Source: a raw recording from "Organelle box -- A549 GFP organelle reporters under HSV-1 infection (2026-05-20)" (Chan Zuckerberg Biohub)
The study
Live A549 human lung adenocarcinoma cells, with one GFP-tagged organelle marker per well, were filmed uninfected or with mCherry-tagged herpes simplex virus 1 (HSV-1) at MOI 3.

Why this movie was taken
It is one of 16 fields from infected well C5 with the RAB11A marker; 9 uninfected fields come from well D5. Nobody chose it for what it shows, so it may be uneventful. Fields of one well may overlap and are not independent replicates. Four panels show the same field: top left, GFP-RAB11A (recycling endosomes), a maximum projection that may not span the cells' whole depth; top right, label-free phase, one plane; bottom left, the virus's mCherry, which fills infected cells, one plane; bottom right, Hoechst (DNA), one plane. Spinning-disk confocal, 0.349 µm per pixel. Only 8 frames, at 0, 3, 6, 9, 12, 15, 18 and 21 h after virus was added; cells can move, divide or detach unseen between frames. Contrast is fixed, fluorescence is shown with gamma 0.7, and the brightest parts can saturate. Bleaching, drift and focus are uncorrected.

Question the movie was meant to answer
Do the RAB11A signal, cell shape, viral mCherry and nuclei change over 21 h after virus is added, and if so, when and in which cells?

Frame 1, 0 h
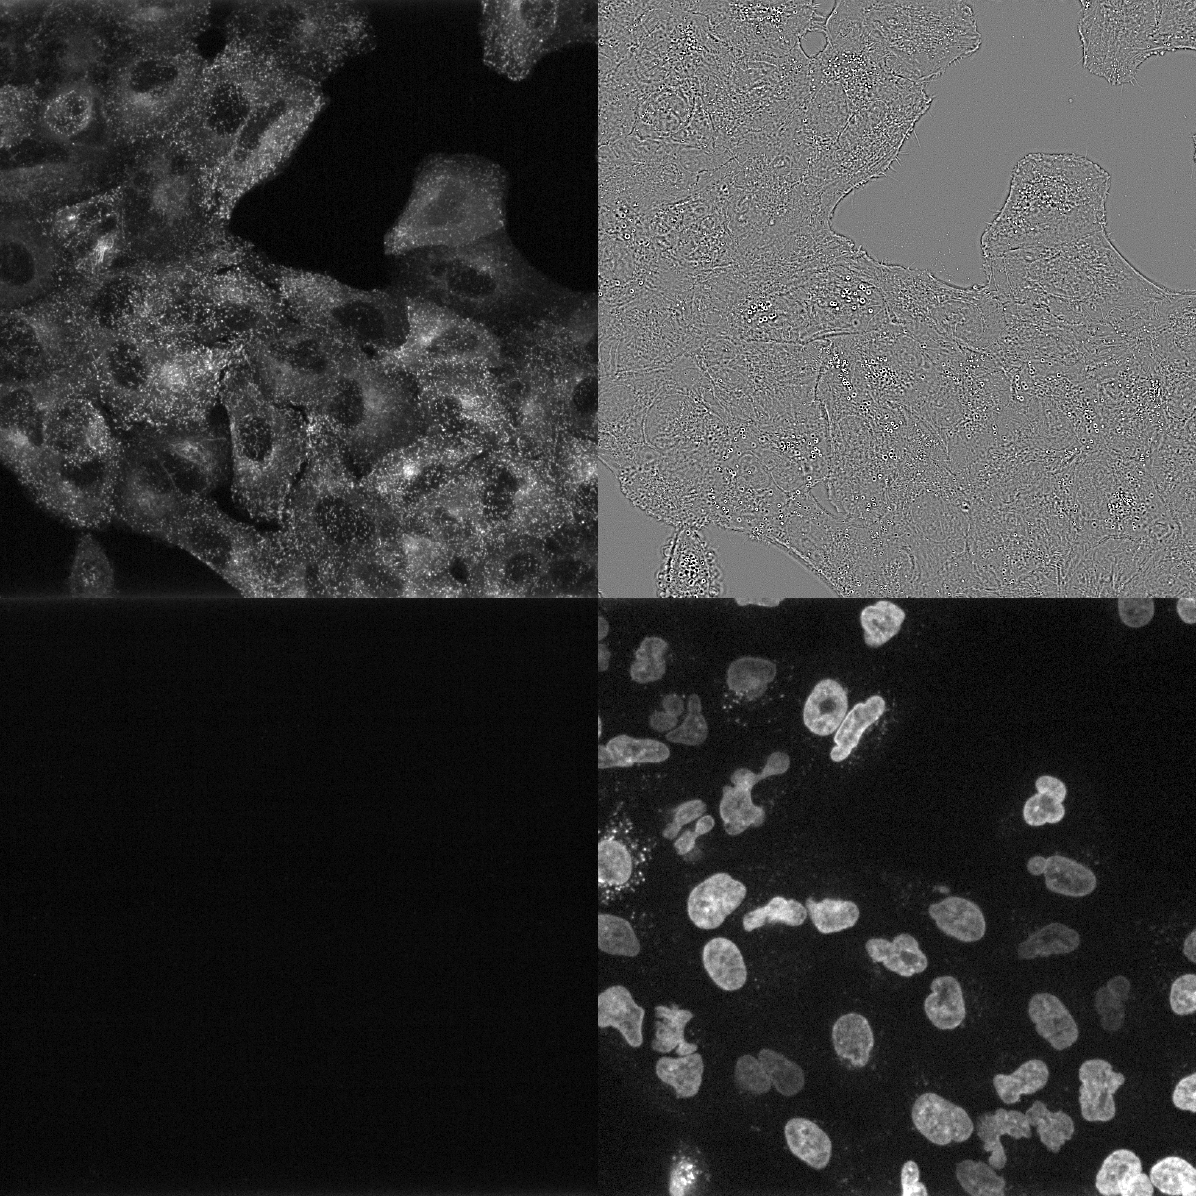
These A549 cells are lung epithelial tumour cells growing as a flat, adherent sheet, and at 0 h they show no sign of viral gene expression. RAB11A is a small GTPase that, in its GTP-bound form on recycling endosomes, recruits motor adaptors and tethers that return internalised receptors and membrane to the surface. GFP-RAB11A marks this pool as fine puncta scattered through the cytoplasm, and in some cells as a brighter cluster beside the nucleus, probably the recycling compartment around the centrosome. Nuclei exclude most of the signal, and cells differ in expression, so each is best compared with itself later.

HSV-1 from other work is known to deliver its genome to the nucleus, replicate there, and then use host membranes to envelope new capsids; whether RAB11A endosomes are redistributed is what this well can test. The mCherry panel is dark, as expected before the virus has made reporter protein, so it cannot show which cells have taken up virus.

The cells are well spread, with smooth free edges along the open gaps. Many nuclei are already lobed or apparently segmented, and a few cells carry Hoechst-positive cytoplasmic specks, so neither feature should later be credited to infection by itself.

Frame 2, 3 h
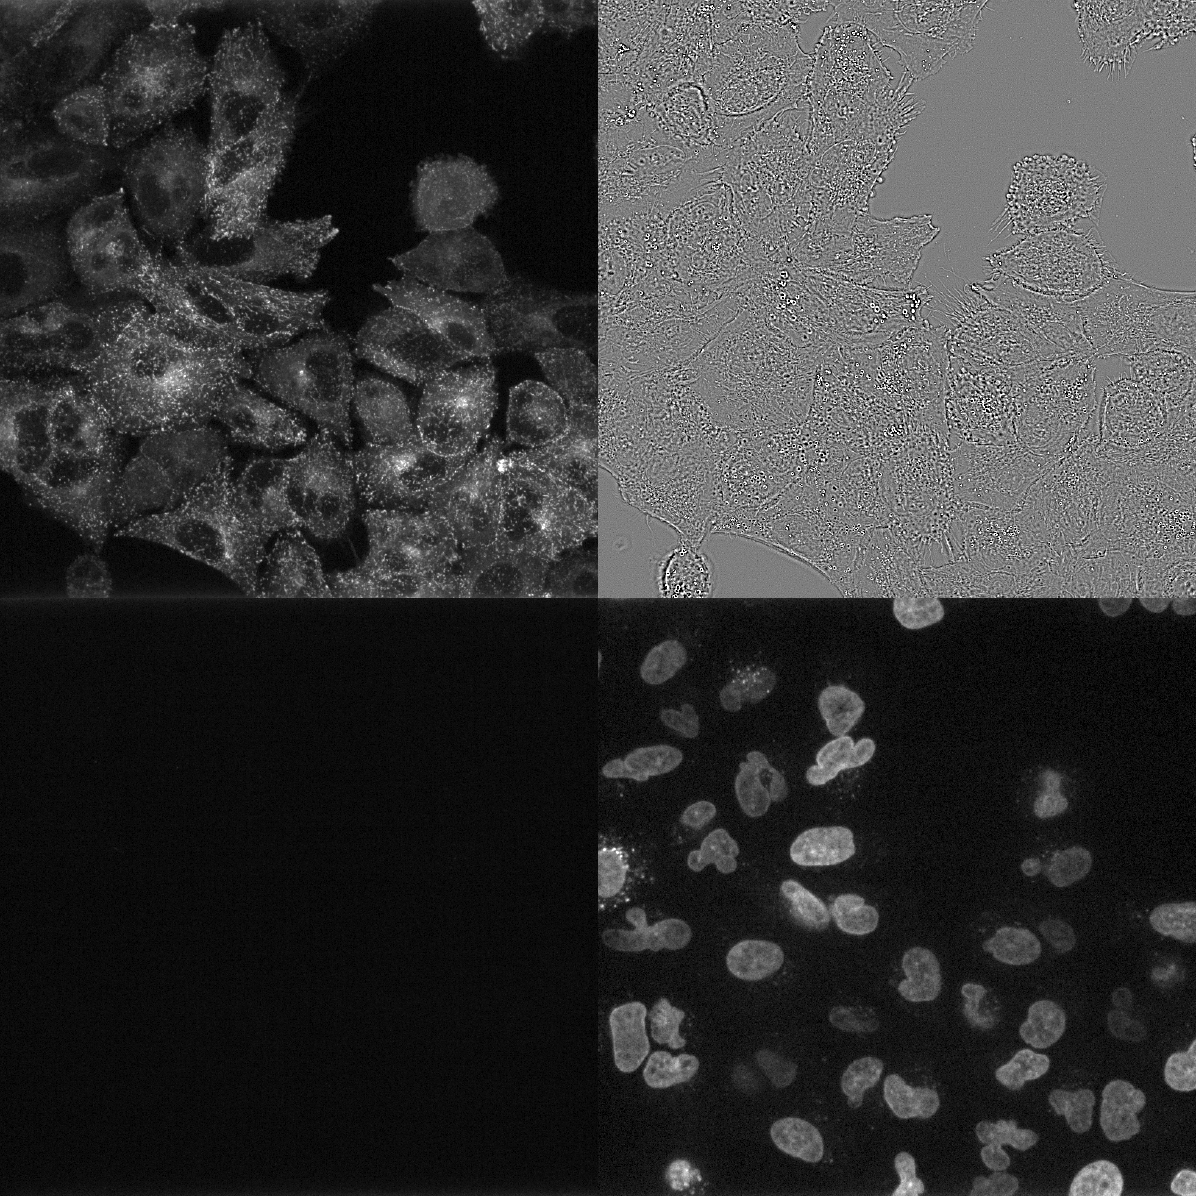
The cells are pulling in before any reporter is detectable: mCherry is still dark in every cell at 3 h. The cell projecting into the open gap has shrunk from a broad, spread shape to a compact, rounded one, leaving thin retraction fibres on the substrate. The smooth margins around the gap have become spiky, and cells inside the sheet now show separate outlines with dark clefts between them. Actomyosin contraction with loss of adhesion probably drives this. Uninfected sheets do the opposite over the same 3 h, spreading further into their gaps, so handling or imaging stress alone is an unlikely cause. Early infection is the better reading: in other work HSV-1 early gene expression rounds cells, and mCherry needs time to accumulate and mature.

RAB11A endosomes remain punctate, with juxtanuclear clusters in several cells. Puncta line the borders of some contracted cells, which may reflect the smaller, thicker cell shape rather than altered recycling. Nuclei have shifted with their cells but show no consistent remodelling. Their Hoechst dims about twice as much as in uninfected fields, so bleaching is at most part of it; nuclei lifting out of the single focal plane as cells thicken is likely.

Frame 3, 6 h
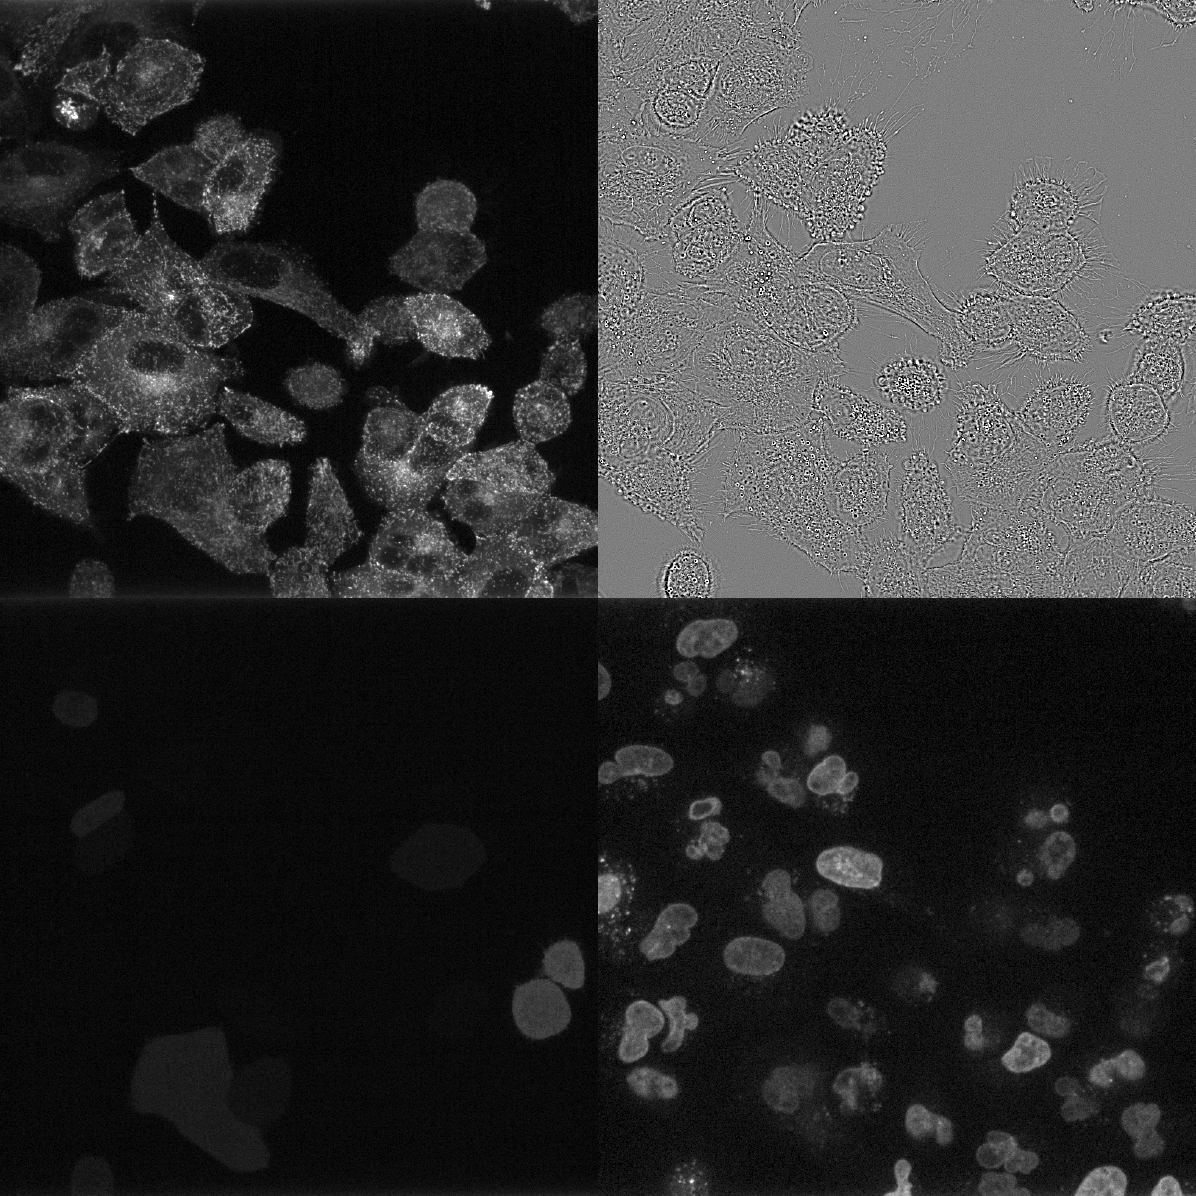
The virus is now expressing its reporter: by 6 h roughly eight or nine cells show mCherry at different levels, so expression starts asynchronously. Variation in virus dose and in the timing of gene expression probably contributes. The brightest are two adjacent rounded cells.

The sheet has meanwhile broken into islands. Cells shrink from their neighbours, open wide gaps and leave retraction fibres, consistent with continuing contraction and adhesion loss. Rounding and reporter do not match cell for cell: one large mCherry-positive cell remains spread, while a newly rounded isolated cell is essentially dark. Dark cells may be infected but below detection, or stressed.

One mCherry-positive cell has a small nucleus with Hoechst confined to its rim. Viral replication compartments push chromatin outward in other work, but a similar ring in a reporter-dark cell and the single focal plane make this tentative.

RAB11A shows no shared response: it forms a coarse juxtanuclear cluster in one small positive cell, is diffuse with fine puncta in the spread one, and stays punctate in many dark cells.

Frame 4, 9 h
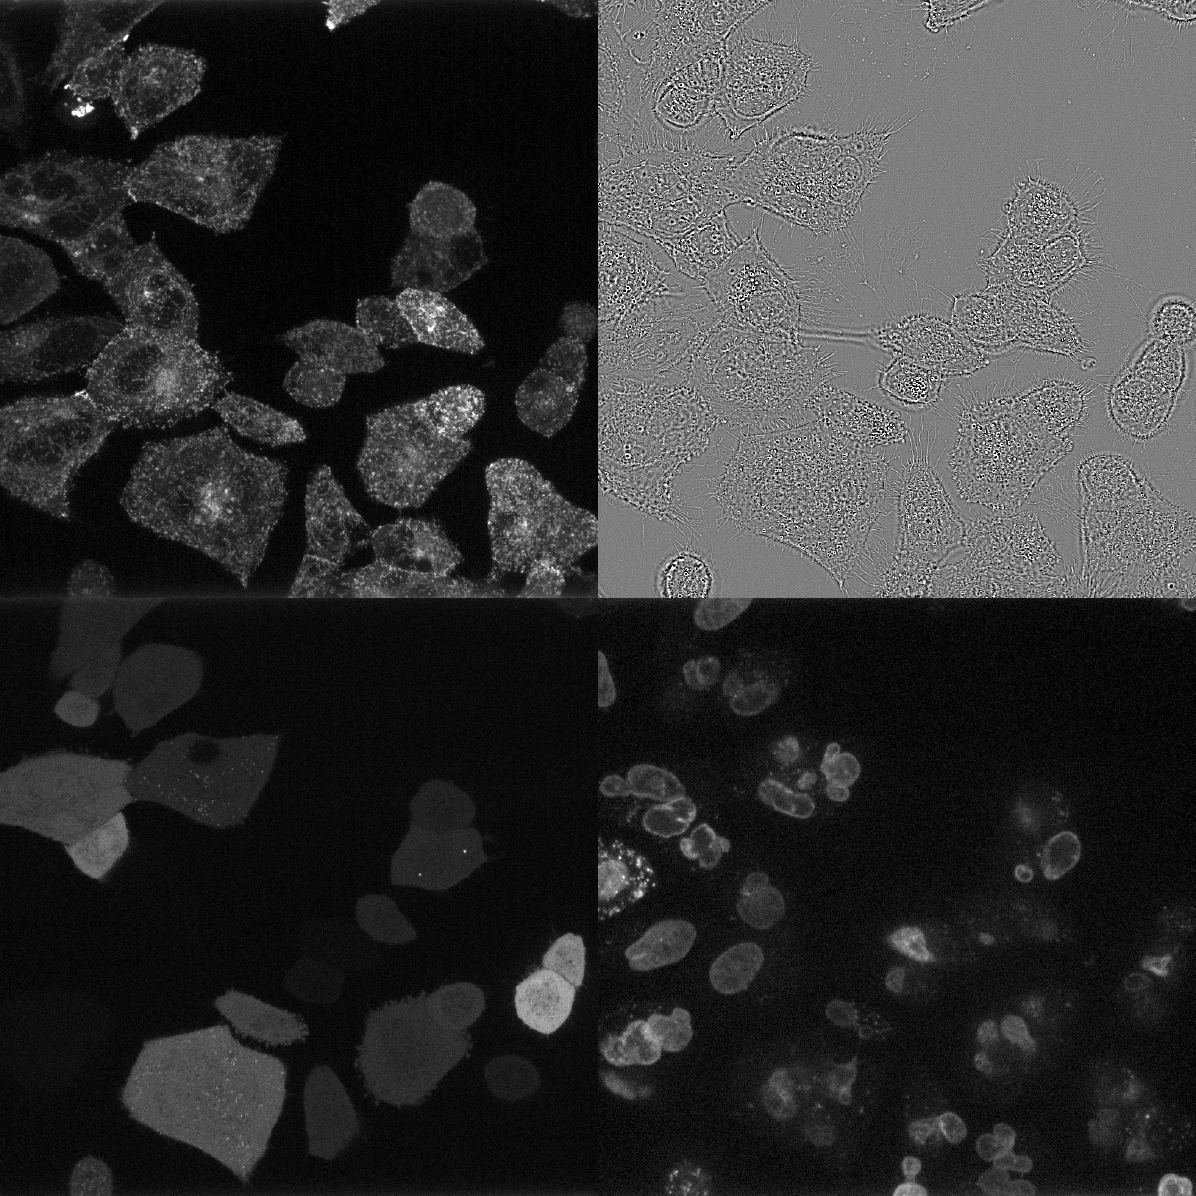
Viral gene expression is now spreading through the field and rising in cells already making reporter. The mCherry-positive count more than doubles to over twenty by 9 h, and the brightest 6 h cells brighten strongly, although some neighbours remain near background, so expression is still asynchronous.

Some infected cells may be fusing. The large positive cell and its dimmer neighbour now lie in one outline, with uniform mCherry apart from fine puncta, and several nuclei; a cluster beside the gap has likewise become one broad polygon, though a small dim patch in it has not shared its reporter. HSV-1 glycoproteins can drive fusion in other work, but overlap or movement in the unseen 3 h could mimic it. These broad shapes also show that contraction is not one-way, even though the cells together still cover less ground than at 6 h.

More mCherry-positive cells show a bright Hoechst rim around a dimmer interior, a change not seen in uninfected nuclei, strengthening the case for viral compartments pushing chromatin outward.

RAB11A endosomes persist as puncta. In the possible fused cell they now form a central cluster among the nuclei, perhaps from gathered centrosomes, but other positive cells show no shared redistribution.

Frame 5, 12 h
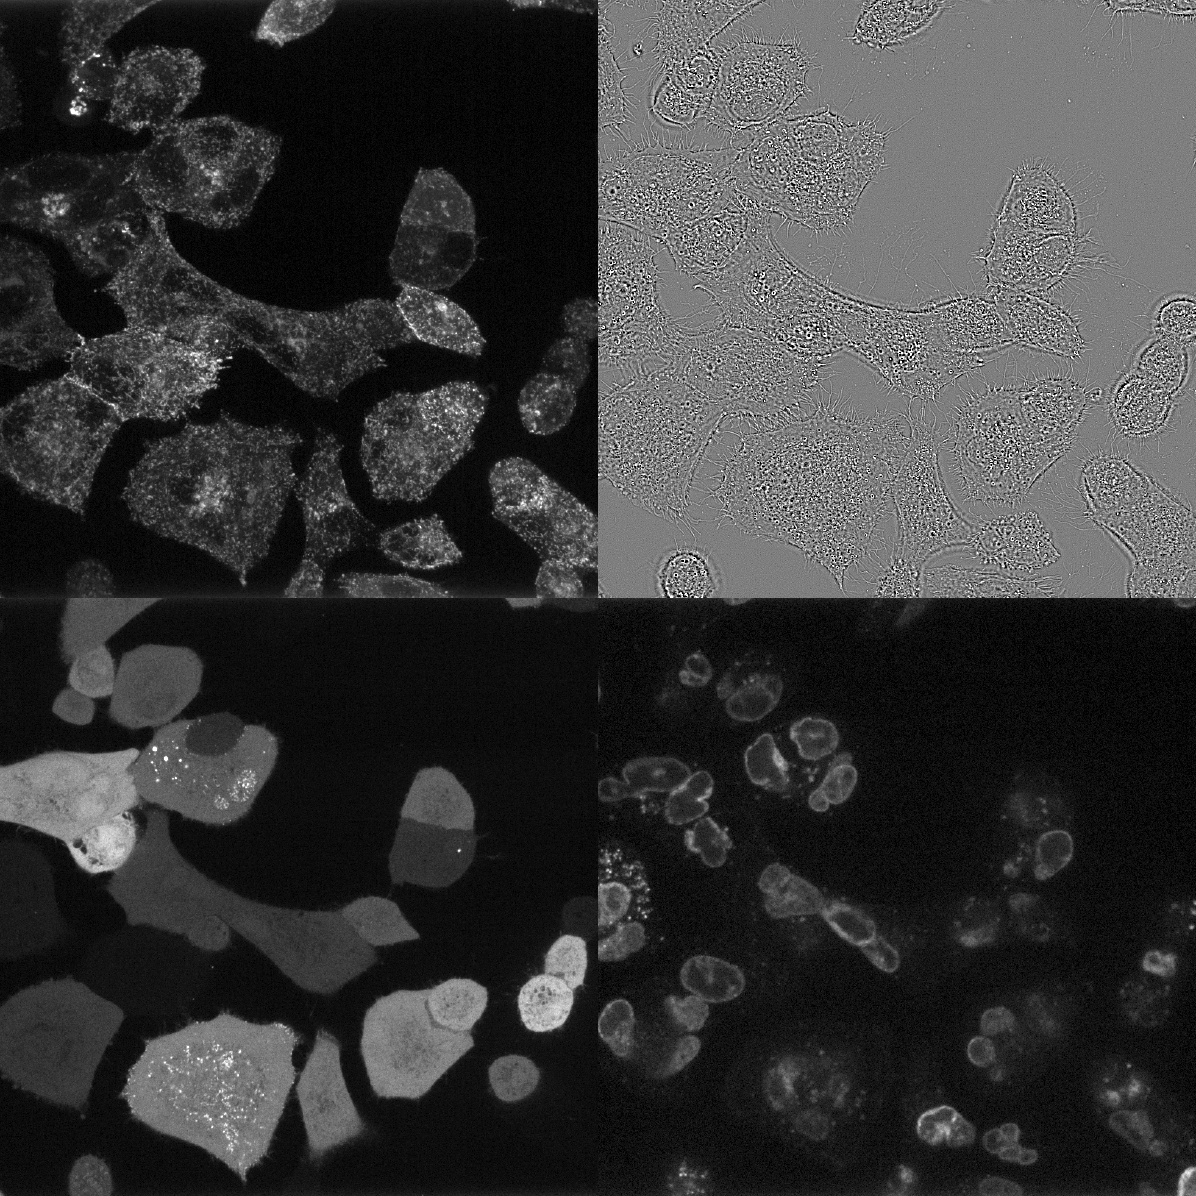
By 12 h most cells are making viral reporter, and the evidence for selective fusion is stronger. Two neighbouring groups joined by only a thin tether at 9 h, one of them reporter-dark, now form a single long body with even mCherry and nuclei in a row, as expected if cytoplasm mixed. A small, slightly brighter nub on its lower margin keeps a sharp edge and is probably a separate cell. The slender positive cell above the large multinucleate one is gone and the large cell now reaches its place, so it merged or detached unseen. Other touching cells keep sharp steps in mCherry, so contact alone does not fuse them.

The large cell and the multinucleate polygon have brightened mCherry puncta that were faint at 9 h. Some of the polygon's puncta fill lobes matching a Hoechst-rimmed nucleus; others are cytoplasmic. Viral assemblies, aggregates or acid-resistant mCherry in lysosomes are possible. Two bright rounded cells contain dark, vacuole-like holes, probably cytopathic. In the cell below the joined body, chromatin has already moved to the nuclear rim although its mCherry is barely detectable.

RAB11A now clusters centrally in the polygon too, but stays scattered in the newly joined body, so gathering is not a uniform response.

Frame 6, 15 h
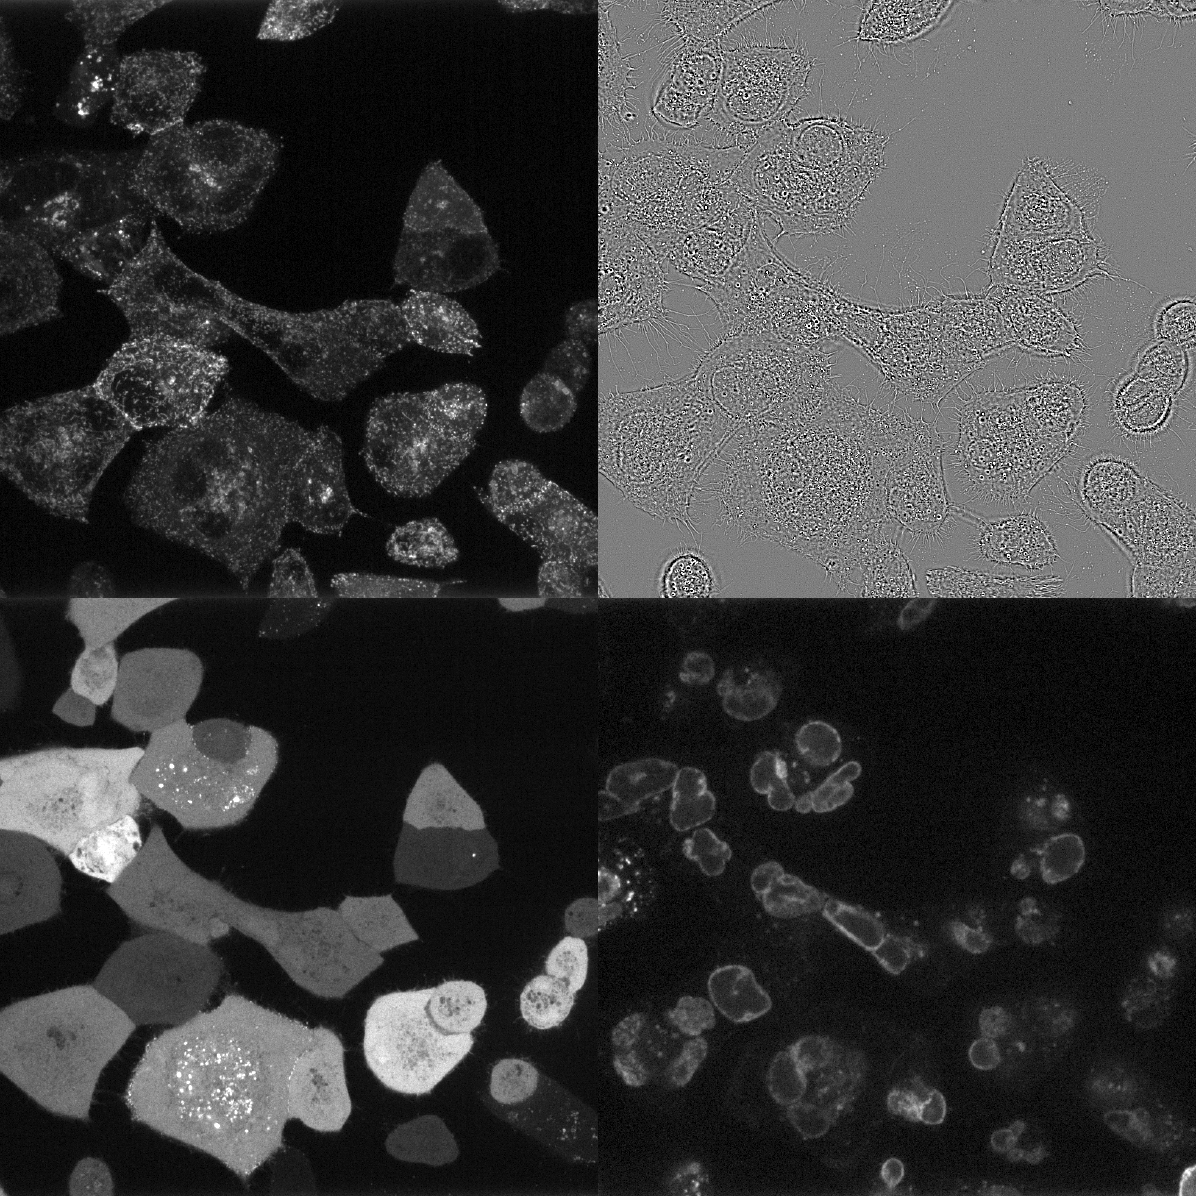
Viral expression is now catching up in late cells: the nearly dark cell below the joined body has become clearly mCherry-positive. That body has brightened along its whole length without an internal step, supporting mixed cytoplasm. Fusion remains selective: a tapered cell on the other side of the large multinucleate cell has rounded up against it, yet a boundary dotted with mCherry puncta persists. The polygon's sharply bounded dim patch contains a nucleus and is probably a separate cell, so not all the nuclei there should be counted as fused.

The large cell's scattered puncta have become coarser and gathered among its nuclei, perhaps through centrosome-directed transport of lysosomes or aggregates.

Clusters of small mCherry-excluding holes are now clear beside the nuclei of many positive cells. In several they coincide with the RAB11A cluster, suggesting swollen endosomes or Golgi membranes around the centrosome, though whether RAB11A coats them is unresolved. RAB11A puncta elsewhere remain dispersed, including in the joined body. Hoechst rims become more common, and the late cell's nucleus swells as its rim becomes nearly continuous, as expected if viral compartments are expanding inside it.

